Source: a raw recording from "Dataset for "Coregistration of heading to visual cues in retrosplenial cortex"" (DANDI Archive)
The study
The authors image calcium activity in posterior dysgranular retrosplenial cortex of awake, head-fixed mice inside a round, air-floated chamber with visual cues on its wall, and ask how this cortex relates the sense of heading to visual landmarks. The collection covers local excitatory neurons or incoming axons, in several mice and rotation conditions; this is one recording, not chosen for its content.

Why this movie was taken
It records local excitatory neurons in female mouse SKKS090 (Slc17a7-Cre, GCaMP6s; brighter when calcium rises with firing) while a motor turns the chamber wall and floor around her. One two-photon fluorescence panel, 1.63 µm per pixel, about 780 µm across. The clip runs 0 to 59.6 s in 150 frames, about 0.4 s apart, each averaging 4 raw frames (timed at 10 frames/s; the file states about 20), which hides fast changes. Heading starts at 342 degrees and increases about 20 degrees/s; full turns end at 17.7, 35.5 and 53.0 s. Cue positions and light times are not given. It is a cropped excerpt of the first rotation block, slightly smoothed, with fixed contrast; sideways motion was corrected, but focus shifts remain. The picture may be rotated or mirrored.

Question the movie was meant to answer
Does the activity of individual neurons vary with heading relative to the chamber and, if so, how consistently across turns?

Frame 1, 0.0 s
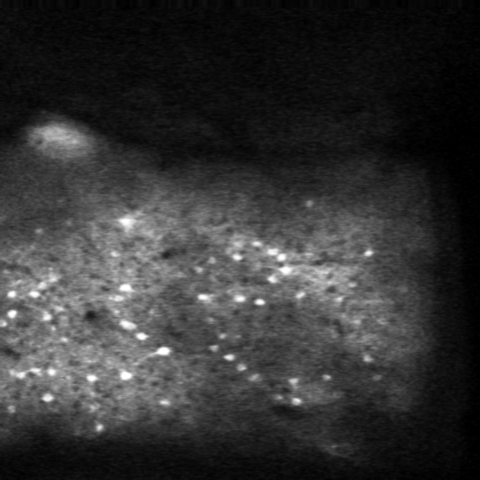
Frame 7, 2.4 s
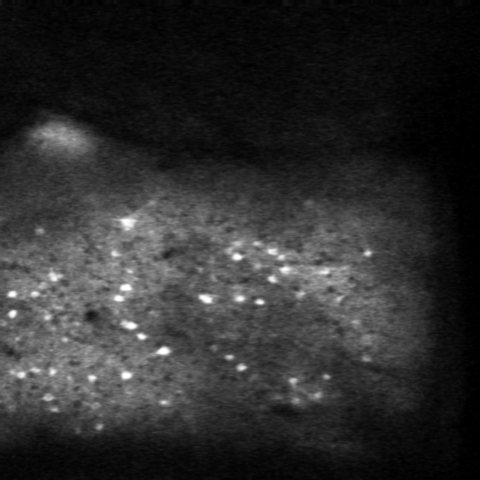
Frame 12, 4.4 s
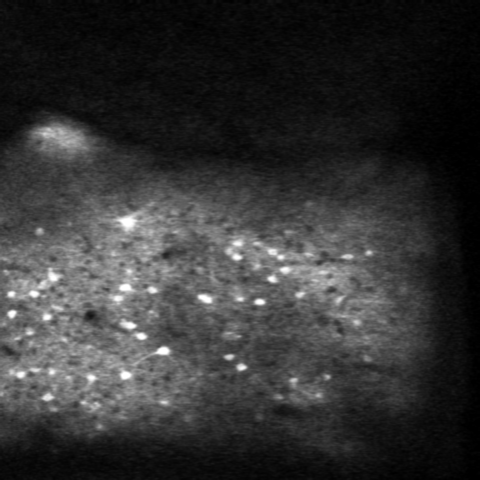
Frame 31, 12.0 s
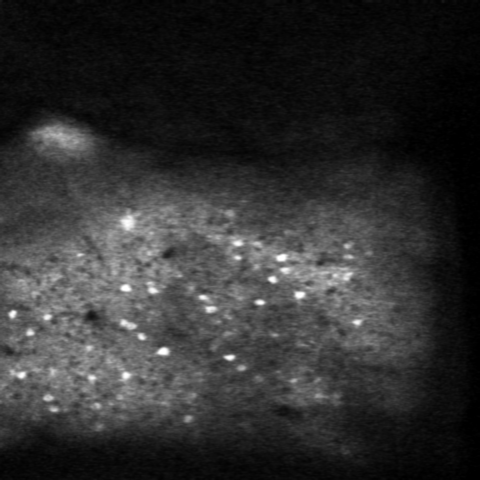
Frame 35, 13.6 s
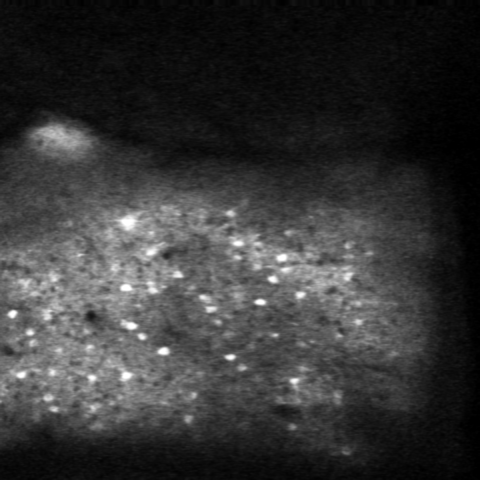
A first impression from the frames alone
Two neighbours swap dominance about once per turn, at broadly similar headings. The notes mention isolated swaps in this pair but not the series. In the sampled frames the cell nearer the lower border is the brighter at about 2.4-6.8, 20.4-20.8, 32-38.8 and weakly 54.4-56 s. Its partner is the brighter at 8.4-15.2, 22-28.8, 42.4-50.8 and 57.6-59.6 s. Dominance passes to the partner between 6.8 and 8.4, 20.8 and 22, around 40, and between 56 and 57.6 s. With the stated clock these are headings of very roughly 135, 55, 75 and 55 degrees, so one swap per turn on four passes. The opposite swap is looser, falling in the sector from about 250 degrees through zero. This could be a pair with opposed heading preferences, visible in their difference although population similarity shows no turn-to-turn repeat. Two cautions: the pair was picked after the fact, and several swaps lie close to depth shifts (20.4-21.6, 38.8-39.2, 51.6 s), so a depth oscillation tilting between two somata could mimic it.

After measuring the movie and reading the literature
Two neighbouring cells alternate, but heading link unproven
Two neighbouring brain cells really do take turns being the brighter as the chamber rotates, but the match to heading over about three turns is loose, no better than the luckiest of 380 neighbouring cell pairs could give by chance, and could not be tested again in the two other recordings that appear to show the same field.

The claim that two neighbouring retrosplenial cells swap dominance by heading does not survive the tests it needs, though the swapping itself is real. No other recording shows both cells, the later turns are not in this clip, and there is no z-stack, so the decisive tests could not be run.

What is seen: two somata about 25 µm apart (A upper, B lower) each brighten and fade over several seconds. A is brighter throughout headings 180-240 degrees in 3 of 3 turns; B is brighter for most of 0-60 degrees in 3 of 4 passes. The traces are uncorrelated (r = 0.03), so one does not simply fall as the other rises.

The difference A-B fits heading with R2 0.55 at a best period of 17.0 s, against a 17.7 s turn. Alone this looks suggestive (p 0.024), and A alone gives 0.45 (p 0.001). But A's takeovers range from 347 to 128 degrees, and 44 of 154 eligible adjacent pairs cluster as well or better. It is the best of 380 pairs, and randomised data yield a best pair this good in 9-15% of runs. A turn-wise circular shift gives p = 0.14. Three and a third turns of slow calcium signal cannot separate preference from coincidence.

Focus is neither excluded nor sufficient. A follows one texture component (r -0.72), and five components predict held-out A better (0.52) than heading does (0.33). Yet they fail on A-B, and adding heading to three components lifts held-out prediction of A-B from -0.16 to 0.58, best near the turn period. That counts against my reading; however, 26 other pairs do better under the same model.

In 5657, which appears to be the same field, a soma at A's position is active but untuned (R2 0.04) and nothing is visible at B's. 5652 matches weakly and again lacks B. Depth, day or activity may differ, so this tells against A's tuning and does not test the pair.

The paper reports 14.2% heading cells (452/3179) with preferences spanning all headings, so neighbours preferring different headings would be unremarkable; no neighbour comparison appeared in what I read. Retrosplenial pairs (PMC10932540) and intermingled entorhinal classes (PMC8851479) point the same way, by inference.

I conclude that the exchange is real, and its heading lock is most likely a coincidence of two slow, independent cells (about 60%), with genuine tuning, mainly of A, the main rival (about 27%). 'Not real' in the novelty field means not shown beyond chance and refers to the heading lock only. Cause and circuit mechanism are untested.

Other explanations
1. Genuine heading tuning, chiefly of A (preferred about 179 degrees). About 27%. FOR: R2 0.45 for A, p 0.001, best period 17.5 s; held-out heading prediction 0.57, 0.01, 0.25, 0.43 by turn, so nil on one of four; the turn-period gain above. AGAINST: A is 1 of 184 cells; crudely deconvolved A is unreliable (r -0.10, p 0.65); the soma at A's position in 5657 is untuned. For B: R2 0.23 (p 0.23), best period 34 s, held-out prediction -0.19, although deconvolved B reaches r 0.46, p 0.11, and with texture regressed B's heading R2 rises to 0.40.
2. Axial motion tilting between somata. About 10% as main cause; partial contribution likely; not excluded. FOR: A follows texture component 2 (r -0.72), 3 components explain 44% of A-B, 58% of A, 62% of B; five components predict held-out A better (0.52) than heading does (0.33), and three predict B at 0.33; local texture is more alike in same-state than opposite-state frames at 3-8 s (0.810 vs 0.756) and 20-30 s (0.742 vs 0.706). AGAINST: no component has heading R2 above 0.17, lateral shift 0.01; A-B keeps heading R2 0.44 after regression; components do not predict held-out A-B (-0.16); footprints keep width 3.25-3.56 px; one turn apart, same and opposite states look equally alike (0.713 vs 0.715). The components may contain neuropil activity.
3. Reciprocal inhibition: r = 0.03 between A and B. Under 3%; mechanism untested.
4. Saturation or neuropil bleed: unlikely to cause the exchange; clipping would flatten, not reverse, it.

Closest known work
PMC10082791 (opened) is nearest: same dataset; RSC heading cells with preferences spanning all headings. Differs: no neighbour comparison in the parts read. What would be left as new is only the 25 µm adjacency of two opposed preferences, which is not established here.
PMC10932540 (passages opened): preferred-direction differences of simultaneously recorded RSC head-direction pairs, less rigid than in ADn after cue rotation. Differs: tetrodes, freely behaving, no anatomical neighbours in the passages read.
PMC8851479 (passages opened): in entorhinal cortex all classes except grid cells intermingle. Differs: other cortex, cell classes rather than preferences.
PMC7318612 (search opening only, not opened): axial artefacts in awake imaging need a reference volume; relevant to rival 2.

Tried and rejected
Set aside after checks: duplicate frames, lateral shift, ROI size, neuropil coefficient. Population tuning in this movie: first-harmonic test passed by 4.3% of cells at 0.05 (chance) and 2.2% at 0.01; turn correlation by 13.6% and 4.9%, above the nominal rate, so some cells may carry turn-locked activity or the surrogates may be too lenient. Mean R2 over cells has no clear peak at the turn period. Matching to 5657: 17 cells matched of 181 in overlap, no common preference offset (weighted p 0.80), low power. Deconvolution was a crude AR1 difference, not OASIS.
Excerpting and averaging: the 60 s excerpt (3.4 turns) can by itself make a slow signal look turn-locked. Averaging 4 frames hides fast events but cannot create several-second exchanges. The single optical plane leaves depth uncontrolled.

